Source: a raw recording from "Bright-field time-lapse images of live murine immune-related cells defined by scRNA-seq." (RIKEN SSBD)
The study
The depositors filmed single live mouse cells without labels, then isolated each with an automated cell picker and profiled it by single-cell RNA sequencing, which gave its type. One set covers three cell lines (T cell, leukemia, hematopoietic progenitor), the other primary blood CD4+ T, CD8+ T and B cells.

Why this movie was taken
It is one of many recordings collected to pair bright-field movies with sequencing-defined cell types, and was not chosen for a particular event. It shows one cell assigned to the hematopoietic progenitor line, apparently imaged in a mixture of the three lines (inferred from the file name). No treatment, stimulus or control is recorded; medium, temperature and substrate are unknown. Greyscale transmitted light, Nikon Ti2-E, 20x objective, one focal plane; brightness is optical contrast and depends on focus, not a reporter. 30 frames, 1 min apart, 0 to 29 min. The field is 32 x 32 µm, enlarged 4x from 100 x 100 px (0.08 µm per pixel as shown), with fixed contrast and no averaging. The crop appears re-centred on the cell in each frame (inferred), so travel cannot be judged and surrounding objects may shift; any other cell is of unknown type.

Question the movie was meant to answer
What do the outline, internal texture and surface of a live cell of this type look like in bright field, and do they change over 29 min?

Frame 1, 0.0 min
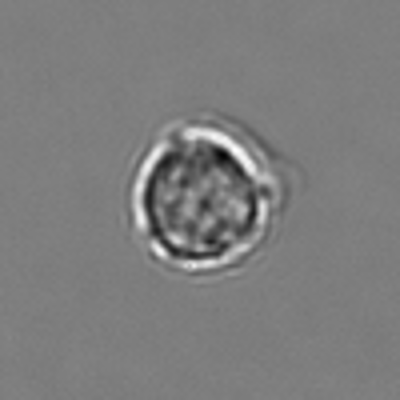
This is a single live mouse blood-progenitor cell, assigned to the hematopoietic progenitor line by sequencing after filming. In lines like this, a large nucleus typically fills most of the cell and leaves a thin shell of cytoplasm with mitochondria and vesicles. Beneath the membrane, an actin-myosin cortex under tension rounds up a loosely attached cell. Where the cortex weakens or detaches, pressure can push out a bleb; where actin polymerizes, the cell can extend a ruffle or protrusion. With no stimulus recorded, the movie probes how much the surface and interior rearrange on their own over 29 min.

The cell is now rounded, about 11 µm across, as expected of a tensed cortex, but its refractile edge is broken at three places. On one flank a small knob about 1 µm wide sits at a break, and a faint, thin outline runs outside the main edge along roughly a quarter of the circumference, reaching 2–3 µm out beside the knob. This could be a thin lamella or ruffle partly out of focus, or a shallow bleb; one frame cannot decide. The breaks could likewise be folds or lifted membrane rather than wounds. The mottled interior probably combines chromatin and organelles, but no nuclear boundary can be traced. The cell shows no division furrow, fragmentation or gross swelling.

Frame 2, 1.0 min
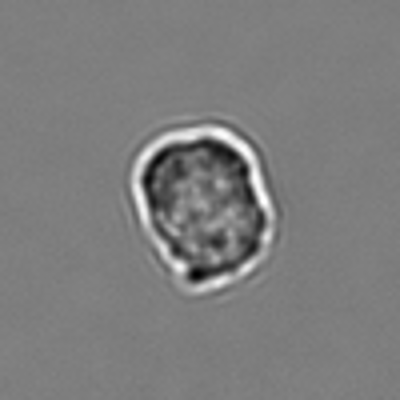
The cell has broken its round symmetry within one minute, so its cortex is being remodelled rather than simply holding a sphere under even tension. It is now about 13 µm long and 10 µm wide, with flattened flanks, shallow dents and a blunt corner at one end, where a dark patch lies just inside the edge. Uneven actin-myosin contraction probably squeezes the flanks and pushes cytoplasm toward that corner, or actin polymerization there pushes the membrane out. The shape alone cannot separate the two, and a cell that rolled or tilted could also present a longer profile.

The flank knob and its faint outline are no longer visible, which fits a short-lived bleb or ruffle that retracted, though it may have left the focal plane. The edge now closes almost all the way around, so the earlier gaps were not lasting membrane defects. The interior mottling has rearranged too, but individual organelles cannot be matched across a minute.

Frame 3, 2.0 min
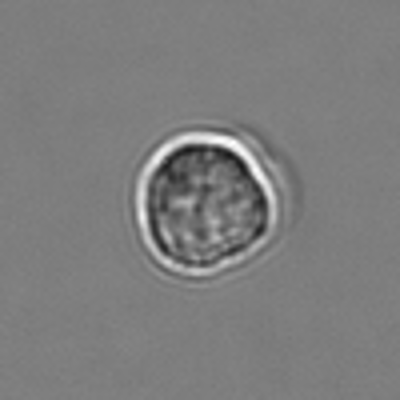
The cell has pulled back toward a sphere within a minute, so the elongation was a reversible deformation rather than the start of stable polarity. It is now about 11 µm across in both directions, and the blunt corner and its dark patch are gone. Cortical tension probably smoothed the bulge by drawing cytoplasm back in, although a tilted cell seen end-on would also look rounder. Rounding is incomplete: one flank keeps a shallow dent and an adjoining blunt shoulder, so tension is probably still uneven.

Next to that shoulder, the cell shows a faint, thin arc reaching about 2 µm beyond its main edge, on the same side of the cell as the outline in the first frame. Its low contrast suggests a thin lamella or ruffle with few organelles, or a shallow bleb partly out of focus. Its return on that side suggests that one region of the surface protrudes repeatedly, perhaps near a contact with the dish, although a roll between frames could bring a different patch there. Apart from the arc, the edge is continuous and gives no sign of rupture.

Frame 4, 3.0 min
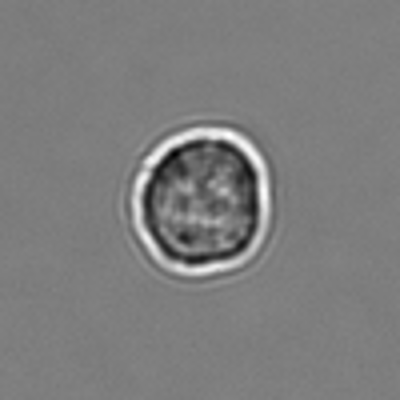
The cell has withdrawn its thin outer arc and smoothed the adjoining shoulder and dent within a minute, so this surface feature is short-lived, like the one in the first frame. A ruffle or thin lamella losing its actin support, or a shallow bleb pulled in as cortex re-formed beneath it, would both fit this speed. The edge band and the dark zone inside it are also slightly broader, suggesting a small focus change that could have hidden a remnant of the arc.

The cell stays close to round, about 11 by 12 µm, so cortical tension probably still dominates its shape. It is not evenly curved: the flank that carried the arc is now flatter, and the opposite flank has a small notch in its otherwise continuous edge. The notch could be a membrane fold or a local cortical irregularity, and one frame does not show rupture. Interior mottling has changed again, but organelle movement, rotation and focus cannot be separated.

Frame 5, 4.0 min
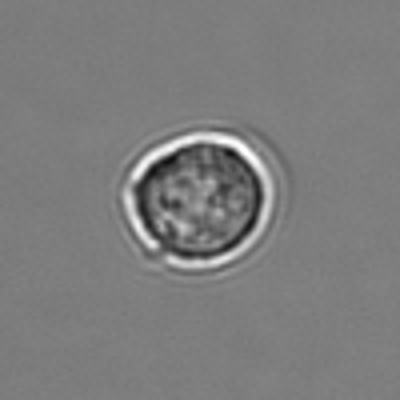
The cell has kept its overall size but redistributed its curvature: it is still about 11 by 12 µm, with its longer axis now turned by about 60° from its direction a minute ago. Uneven cortical tension could do this by letting one flank bulge while the others tighten, though a roll of a slightly oblong cell would look similar. The formerly flattened flank is now smoothly rounded, while the opposite flank, which carried the notch, has pushed out into a blunt corner.

Outside the rounded flank the thin arc has returned, fainter than before and less than about 2 µm beyond the edge. It has now appeared on the same side of the cell at 0, 2 and 4 min and was missing at 1 and 3 min, so a thin lamella or ruffle there probably comes and goes, or moves in and out of focus.

The notch, or a similar one, now sits at the corner, and a second, wider gap has opened about 6 µm farther along the same flank. The stretch between them probably marks a patch of membrane lifted or folded relative to its neighbours, such as a broad, shallow bleb or the base of a ruffle. Rupture is less likely, because the cell has not swollen or lost its interior texture, and earlier gaps closed within a minute.

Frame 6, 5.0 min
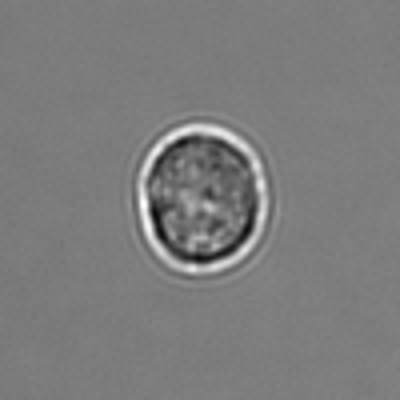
The cell has resealed its outline into a smooth oval within a minute, which supports a short-lived fold or shallow bleb at the two gaps rather than torn membrane. The blunt corner has gone and the edge is continuous, as expected if the cortex re-formed under the raised patch and drew it back in. The outer arc has gone again too, and no knob is visible, so the surface is in one of its quieter moments.

The cell is about 10.5 by 12 µm with little change in projected area, so the gaps closed without obvious swelling or shrinkage. Its long axis has turned again, by about 80°. Shifting cortical tension could squeeze first one pair of flanks and then the other, but a slightly oblong cell rolling on a loose contact would look the same and could also carry the patch out of view. One flank keeps a slight shoulder, so curvature is still uneven. The interior mottling has changed too much to trace organelles, leaving rolling unresolved.

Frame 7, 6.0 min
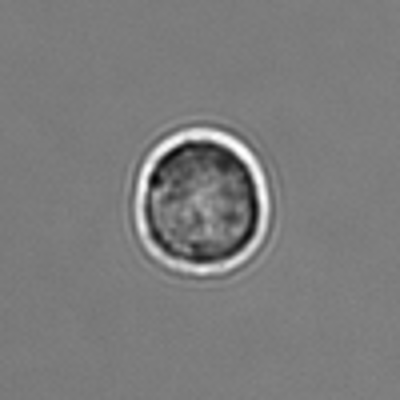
The cell has stayed quiet for a second minute: its cortex keeps a closed, fairly smooth outline, and the cell has relaxed only slightly toward round, to about 10.7 by 11.7 µm. The long axis has not turned this time, so the earlier large switches of axis were not a steady rotation. They fit intermittent squeezing or occasional rolling better, though one calm interval cannot choose between these. The slight shoulder has smoothed out, probably as tension evened along that flank, while the opposite end is broader and a little flattened at its corners.

A compact dark spot, just under 1 µm across, now lies against the inside of one flank. It could be a vesicle or granule brought close to the membrane, or a small inward fold of the surface. The edge band is broader and the fine interior mottling softer, which points to a focus shift, so this does not show that organelles or chromatin have reorganized.

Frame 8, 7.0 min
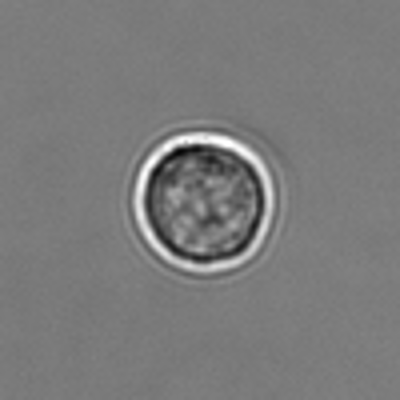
The cell has relaxed to its roundest shape so far, about 11.1 by 11.4 µm, with a third minute of closed, smooth main edge. Its projected area is almost unchanged as the long axis shortens and the flanks widen, so this looks like redistribution of the same contents under more even cortical tension, not swelling or shrinkage. An oblong cell rolled end-on could look as round, but would tend to show a smaller profile, which is not seen.

The surface is not entirely still. A faint trace of the thin arc is back outside the same flank that carried it at 0, 2 and 4 min, about 2 µm beyond the edge and much weaker. The cell therefore probably keeps or re-forms a thin lamella or ruffle there while the main body rounds up, mostly out of the focal plane.

The compact dark spot inside the flank has gone, so it was not a lasting feature of that site: a fold may have flattened, a vesicle may have moved, or either may have left focus. The interior shows more distinct light and dark patches, which could be chromatin and organelles coming into focus; no nuclear boundary is traceable.

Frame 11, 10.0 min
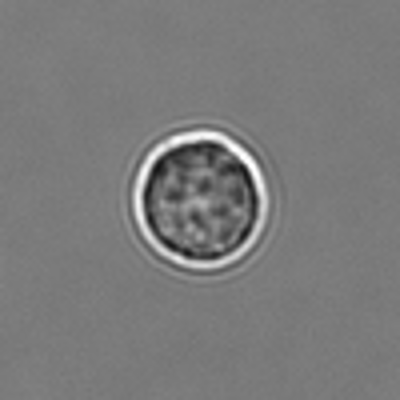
The cell extends its near-spherical pause with low-amplitude cortical remodelling, while its contents turn together inside the outline. From 8 to 9 min the interior pattern, including a compact dark spot near the edge, matches after a turn of about 30° in the focal plane; from 9 to 10 min it barely turns. The spot's move around the edge therefore belongs to a shared rotation rather than one vesicle drifting alone. The whole loosely attached cell probably swivelled. Active rotation of the nucleus is less likely at this speed: it averages about 50° per hour in spread epithelial cells (PMC12387757).

The outline changes only slightly. At 8 min one flank is flattened, by 9 min a blunt peak and adjoining shoulder stand elsewhere, and at 10 min that region still has a corner beside a straightened, slightly dented flank. Local actin-myosin contraction probably flattens patches of cortex while neighbouring membrane bows out, though the turn could also carry existing unevenness around. The edge stays closed and no separate bleb or lamella stands out.

The cell is now about 10.7 by 11.1 µm. Its slightly smaller profile comes with a thinner edge band, so focus could explain it and volume loss is not shown. By 10 min the spot is only a diffuse patch, and the sharper dark patches cannot be assigned to chromatin or organelles.

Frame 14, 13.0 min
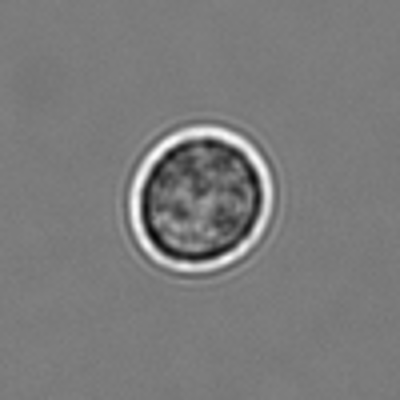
The cell first evens out its surface and then stretches into a mild oval, so its cortex is still changing shape without letting a visible bleb or ruffle form. By 11 min the corner and dented flank have smoothed while a blunt shoulder stands out farther around. At 12 min the cell is nearly round, with one slightly flattened flank, and at 13 min it is a smooth oval of roughly 11 by 12 µm.

The last step looks more like real deformation than rolling: several dark interior patches keep roughly the same arrangement from 12 to 13 min as the outline lengthens. Cortical tension probably eased along one axis or tightened across the other, though the match is tentative. These patches may be chromatin or organelle clusters. A small bright spot inside the cell at 11 min is gone a minute later, so a vesicle may have moved or left focus.

The broader edge band again suggests a focus change, so the slightly larger profile does not show swelling.

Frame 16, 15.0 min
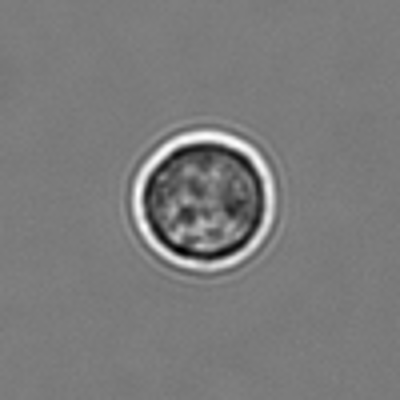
The cell breaks its smooth oval with a brief, local deformation and rounds up again, so its cortex is still active but quickly restores even curvature. At 14 min one flank buckles into a shallow notch about 1–2 µm wide, and the roughly opposite end draws into a blunt peak, giving a profile of about 11.2 by 11.9 µm. By 15 min the notch has closed into a slightly flattened flank, only a hint of the peak remains, and the cell is about 11.3 µm across. Local actin-myosin contraction probably pulled the membrane inward; a neighbouring shallow bleb or ruffle overlapping the edge could look similar.

Two dark interior patches, each about 1–1.5 µm wide, keep roughly the same relative positions through all three minutes while the whole interior pattern turns by about 30° in the focal plane, in the opposite sense to the turn at 8–9 min. The outline's long axis turns about 20° the same way from 13 to 14 min, so the whole loosely attached cell probably swivels back and forth. The pattern holding together argues against a large roll out of the plane and suggests that part of the interior is fairly stable, perhaps nuclear chromatin or clustered organelles. The notch and peak are still new local shapes, because a turn alone would not create them on a smooth oval.

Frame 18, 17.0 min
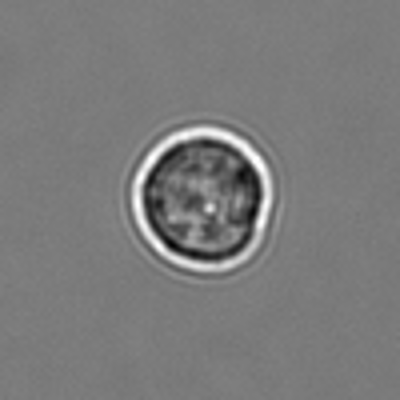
The cell has begun another local surface disturbance, and this one persists in changed form for two minutes, so a patch of cortex is probably passing from outward bulging to inward pull. At 16 min one flank pushes out into a blunt corner with a tiny spur and step in its edge, and a dark patch lies just inside, much as in the first elongation. By 17 min the spur has gone and roughly the same flank is shallowly indented beside a rounded lobe. A small bleb or ruffle retracting as actin-myosin rebuilds beneath it would fit this order. The rest of the outline stays smooth and the cell about 11–11.7 µm across, without evident swelling.

A bright spot under 1 µm wide appears inside at 17 min, resembling the one at 11 min; a refractile vesicle or lipid droplet entering focus is likely. The wider interior pattern still matches at 16 min after a shift of well under 1 µm and no clear turn, so it has held together for about four minutes and the corner at 16 min is not explained by a large roll. At 17 min it matches only tentatively, after a further turn of up to about 30°, so rotation may have contributed to the new dent.

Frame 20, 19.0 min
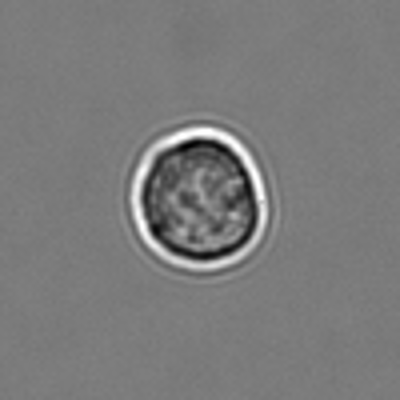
The cell pulls its indented flank back out within a minute, then draws in a different patch of cortex, so the disturbance has not left a lasting lobe or polarity. By 18 min the indentation has filled and the rounded lobe has merged into the outline, but flattened stretches meet at a blunt peak. At 19 min the formerly indented side is nearly straight, while a shallow dent and shoulder lie on the other side of the peak. Actin-myosin tension probably relaxed at the first site and rose at the second, with internal pressure rounding out the membrane between. A small roll could also bring a new dent into profile.

The cell measures about 10.9 by 11.5 µm, with no bleb or lamella. A tiny nick near the old indentation could be a leftover fold, but is close to the resolution limit.

The single bright spot gives way to several weaker ones at 18 min and is gone at 19 min, as expected if a vesicle or droplet moved or left focus.

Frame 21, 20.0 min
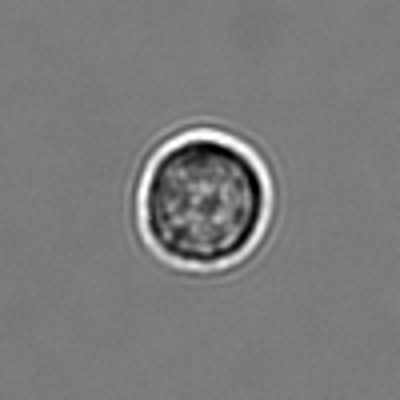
The cell releases both sites of inward pull within a minute, so the second contraction was as short-lived as the first. The dent and shoulder beside the blunt peak have filled in, and the nearly straight flank on the other side now bows outward. Cortical tension probably fell at both places, letting internal pressure round out the membrane. The profile stays about 10.8 by 11.6 µm, so the cell has redistributed its contents without evident swelling. The peak persists in softer form, and the opposite end now has a slightly wavy inner margin, perhaps a small membrane fold or weak local contraction.

The tiny nick is gone, as expected of a transient fold or a resolution-limit effect rather than a wound. A diffuse dark patch now lies inside the peak, and several small bright spots dot the interior. These may be organelles or vesicles, but the earlier patches cannot be matched, so a roll could also contribute to the new outline.

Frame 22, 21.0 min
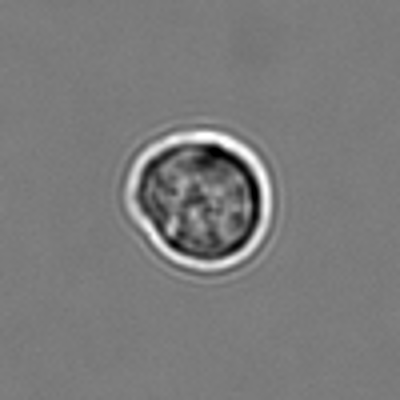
The cell has pushed one flank out by about 1 µm within a minute while drawing in a neighbouring patch, so its cortex is again under uneven tension. The new broad, blunt bulge borders a straightened, slightly dented stretch, pulled in by about 0.6 µm; the opposite flank barely changes. Local actin-myosin contraction at the dent probably drives cytoplasm into a weaker neighbouring patch, although actin-driven protrusion could also form the bulge.

Faint curved lines run just inside the bulge, parallel to its edge. They could be the earlier cortex left behind as membrane lifted away, as in blebs of other cells, or a fold or optical fringe.

The dark patch under the former peak and two near the unchanged flank appear to keep roughly their places, which tentatively favours local deformation over a large roll. The peak has broadened and the wavy margin smoothed. The cell is about 11.9 by 11.0 µm and its projected area rises by only about 3%, without evident swelling, so its contents were probably redistributed.

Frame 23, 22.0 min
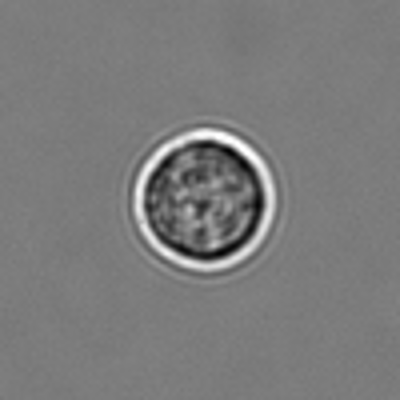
The cell has drawn in the bulge and released the neighbouring dent within a minute, returning to one of its roundest shapes, about 11.3 by 11.4 µm. Cortex probably re-formed or tightened beneath the bulge while tension eased at the dent, letting pressure push that patch back out. The projected area is about the same, so cytoplasm was probably redistributed without evident swelling or shrinkage.

The curved lines inside the bulge can no longer be distinguished. If they marked old cortex beneath lifted membrane, this fits bleb retraction, but a flattened fold or lost optical fringe would look the same. A tiny nick remains in the edge near the former dent, perhaps a leftover fold at the resolution limit.

The dark patches under the former peak and along the unchanged flank no longer match clearly. Organelle movement, a focus change or a roll could explain that, so a roll may also have helped hide the bulge.

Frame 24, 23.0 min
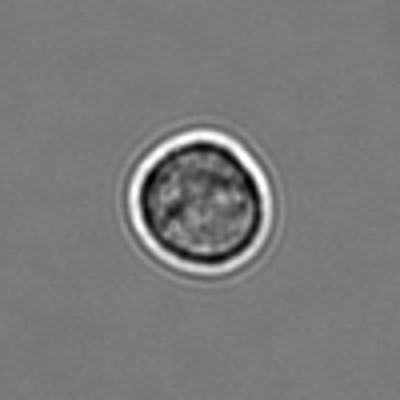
The cell has lost its even roundness within a minute by pulling in several stretches of its surface rather than pushing out a separate bleb. One flank is straightened and slightly dented, and another flatter stretch meets it at a blunt peak; a third, milder flattening lies farther around. Actin-myosin tension probably rose in these patches, leaving the membrane between them to bow outward as corners. The profile is about 11.1 by 11.7 µm, with an area only 2–3% larger, so contents were probably redistributed without evident swelling or shrinkage. A small roll could also bring existing dents into view.

The tiny nick has disappeared and the edge is continuous, again favouring a transient fold or resolution-limit effect over a wound.

Inside, an oblong dark patch about 2 µm long now lies near one flank, and the fine mottling is coarser. Chromatin or clustered organelles may have come into view. The pattern cannot be matched to that of a minute ago, which a roll, a small focus shift or real movement could each explain, so internal reorganization is not shown.

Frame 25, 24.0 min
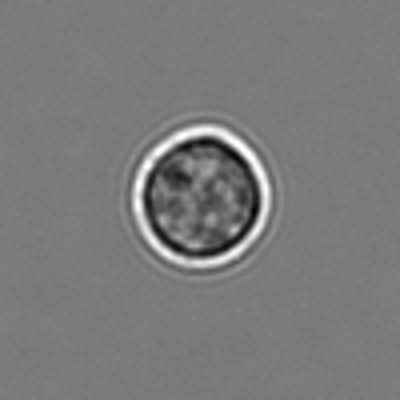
The cell keeps its blunt peak for a second minute while evening out the rest of its surface, so cortical tension is probably relaxing in some patches and holding in others. The flanks meeting at the peak remain fairly straight, with a shallow dent now close beside it, and the milder flattening at the opposite end has rounded out. Local actin-myosin contraction beside the peak probably keeps it pointed while internal pressure fills the relaxed side. The cell is about 11.1 by 11.6 µm. Its profile is about 4% smaller, no more than earlier passing fluctuations, so volume loss is not shown.

The oblong dark patch is gone from its former place, and a broader one lies roughly 2 µm nearer the peak along the same side. If they are the same structure, the interior moved relative to a nearly fixed outline, perhaps through nuclear rotation or organelle drift. The rest of the interior does not match after any simple turn, so a different structure coming into focus is at least as likely. The persistent peak argues against a large roll, unless a similar corner replaced it.

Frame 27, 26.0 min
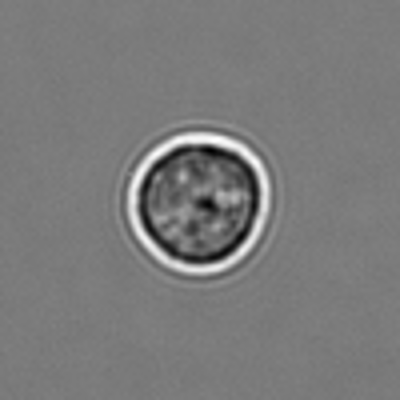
The cell shifts its surface activity to the opposite end and then calms it within a minute, so the two-minute peak was not a lasting front. At 25 min the old peak has rounded off, while the far end bears a low lobe about 3–4 µm wide, with shallow dents on both sides and dark patches just inside its edge. Contracting cortex at the dents probably let pressure bow out the membrane between them; a shallow bleb or ruffle could look similar. By 26 min the lobe is gone and the old peak is a broad, slightly flattened cap. A roll could have helped move these features out of profile.

The cell is now about 11.4 by 11.5 µm, without evident swelling.

A dark patch about 2 µm long appears near the middle beside a bright area at 26 min. It may be condensed chromatin, a nucleolus or clustered organelles entering focus; no continuous path links it to the patch at 24 min, so my suggestion of internal drift gains no support.

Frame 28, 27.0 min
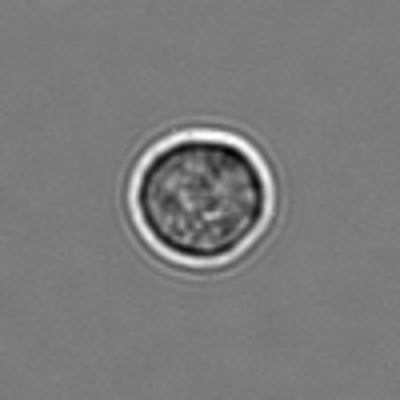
The cell flattens one flank within a minute and becomes slightly oval, so the calm at 26 min was only a pause in cortical activity. A smoothly curved stretch is now nearly straight over 3–4 µm, with a gentle corner at each end, while the rest of the edge stays rounded and closed. Local actin-myosin contraction probably pulled this patch inward and displaced cytoplasm sideways. The profile is about 11.6 by 11.1 µm, without evident swelling, though a small roll could bring a flatter face into view.

The dark band inside the edge thins along the flattened flank, and a faint bright line runs parallel to it. A similar line inside the bulge at 21 min suggested old cortex under lifted membrane; seeing one without a bulge weakens that reading and makes a surface fold or optical fringe more likely.

The central dark patch has faded, and a bright bar about 1 µm long lies nearby. An organelle or vesicle may have moved or changed focus, so the dark patch shows no lasting chromatin condensation.

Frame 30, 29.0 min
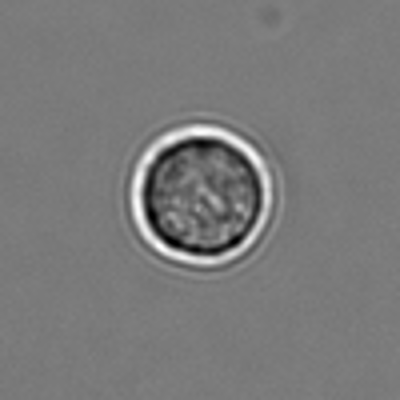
The cell pushes its flattened flank back out, disturbs the edge beside it, then evens out again, so this local contraction also lasts only about a minute. At 28 min the edge has a step and a dimmer stretch 2–3 µm long near one former corner, with a small dark patch just inside, much as at 16 min. A shallow bleb or fold is likely; cortex weakened as tension fell could let pressure lift the membrane there. The step is gone by 29 min, arguing against a lasting tear. The cell ends nearly round, about 11.2 by 11.3 µm, with a few mildly flattened stretches. A very faint arc lies just outside one flank at 29 min, on roughly the side that carried the early arcs, so a thin lamella or ruffle may be forming again.

A bright streak 2–3 µm long now lies near the middle, perhaps an organelle cluster or fold in focus, but it cannot be linked to the earlier bar.

Over 29 min, the cell repeatedly deforms and rounds up without stable polarity, division, evident swelling or fragmentation. The interior turned as a unit in the focal plane at 8–9 and 13–15 min; in most other minutes its mottling changes too much to separate movement, rotation and focus.

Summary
The cell is a live progenitor whose membrane probably rests on a contractile actin-myosin cortex. Tension rounds the cell, while local contraction or weakening dents or bulges its surface. Activity was greatest early: a knob and edge breaks at 0 min, elongation to about 13 µm at 1 min, and edge gaps at 4 min that closed by 5 min. A faint outer arc, probably a thin lamella or ruffle, appeared on the same side at 0, 2, 4 and weakly 7 min, and perhaps again at 29 min. The cell was nearly round at 7 min, then made smaller deformations: a mild oval at 13 min, a notch at 14 min, a corner and spur at 16 min that became a dent at 17 min, a 1 µm bulge at 21 min, a lobe at 25 min, a flattened flank at 27 min and an edge step at 28 min. Most reversed within one or two minutes. The interior turned together by about 30° at 8–9 min and by about 35° the other way from 12 to 15 min, so the cell probably swivelled. It ended nearly round, about 11.2 µm across. No division, fragmentation, evident swelling or lasting front appeared. Myosin, actin and pressure were not measured.

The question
The movie answers this partly. For outline and surface the answer is fairly clear: this cell is mostly a rounded, 11–12 µm body with a refractile edge, smooth at 5, 15, 22 and 29 min but disturbed at 0, 1, 4, 14, 16, 21, 25 and 28 min. Its surface therefore changes repeatedly on a scale of minutes; with one frame a minute, faster cycles would be missed. The interior is mottled throughout. Its pattern can be followed for a few minutes at 8–10 and 11–16 min, when in-plane turning explains much of the change; elsewhere one focal plane cannot separate organelle movement from rolling or focus, and no nuclear boundary is traceable. Of three other recordings of the same line, one is larger and smoother-edged, one ruffles throughout and one has a burst of dents before rounding up, so an active surface is shared but its amount and timing are not. Four cells cannot define the type.

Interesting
1. The largest protrusions and gaps fall within the first five minutes. Settling after handling is not well supported, because two other progenitors are roughest around the middle of their recordings. Intermittent bursts are likelier, though focus drift remains possible. Confidence is high for the pattern in this cell and low for the cause. Filming many cells at different delays after plating, with focus stacks, would test it.

2. Dents and bulges recur at changing sites and usually reverse within one or two minutes, close to the 1–2 min over which blebs retract in other cells (PMC4632591). This suggests local contraction cycles without stable polarity. Confidence is moderate, because rolling could mimic some. Faster three-dimensional imaging of membrane, F-actin and myosin, with and without myosin inhibition, would separate contraction, blebbing and rolling.

3. The faint arc keeps returning on one side, and a second progenitor shows larger crescents of the same kind. A thin lamella or ruffle, perhaps near a contact with the dish, would fit. Confidence is high that it recurs and low for what it is. A membrane dye in focus stacks would show it.

4. The interior turns as a unit, first one way and then back, much faster than the nuclear rotation of about 50° per hour seen in spread epithelial cells (PMC12387757). Swivelling of a loosely held cell is likelier. Confidence is high for the turn and low for the cause. Nuclear and surface labels would show whether both turn together.

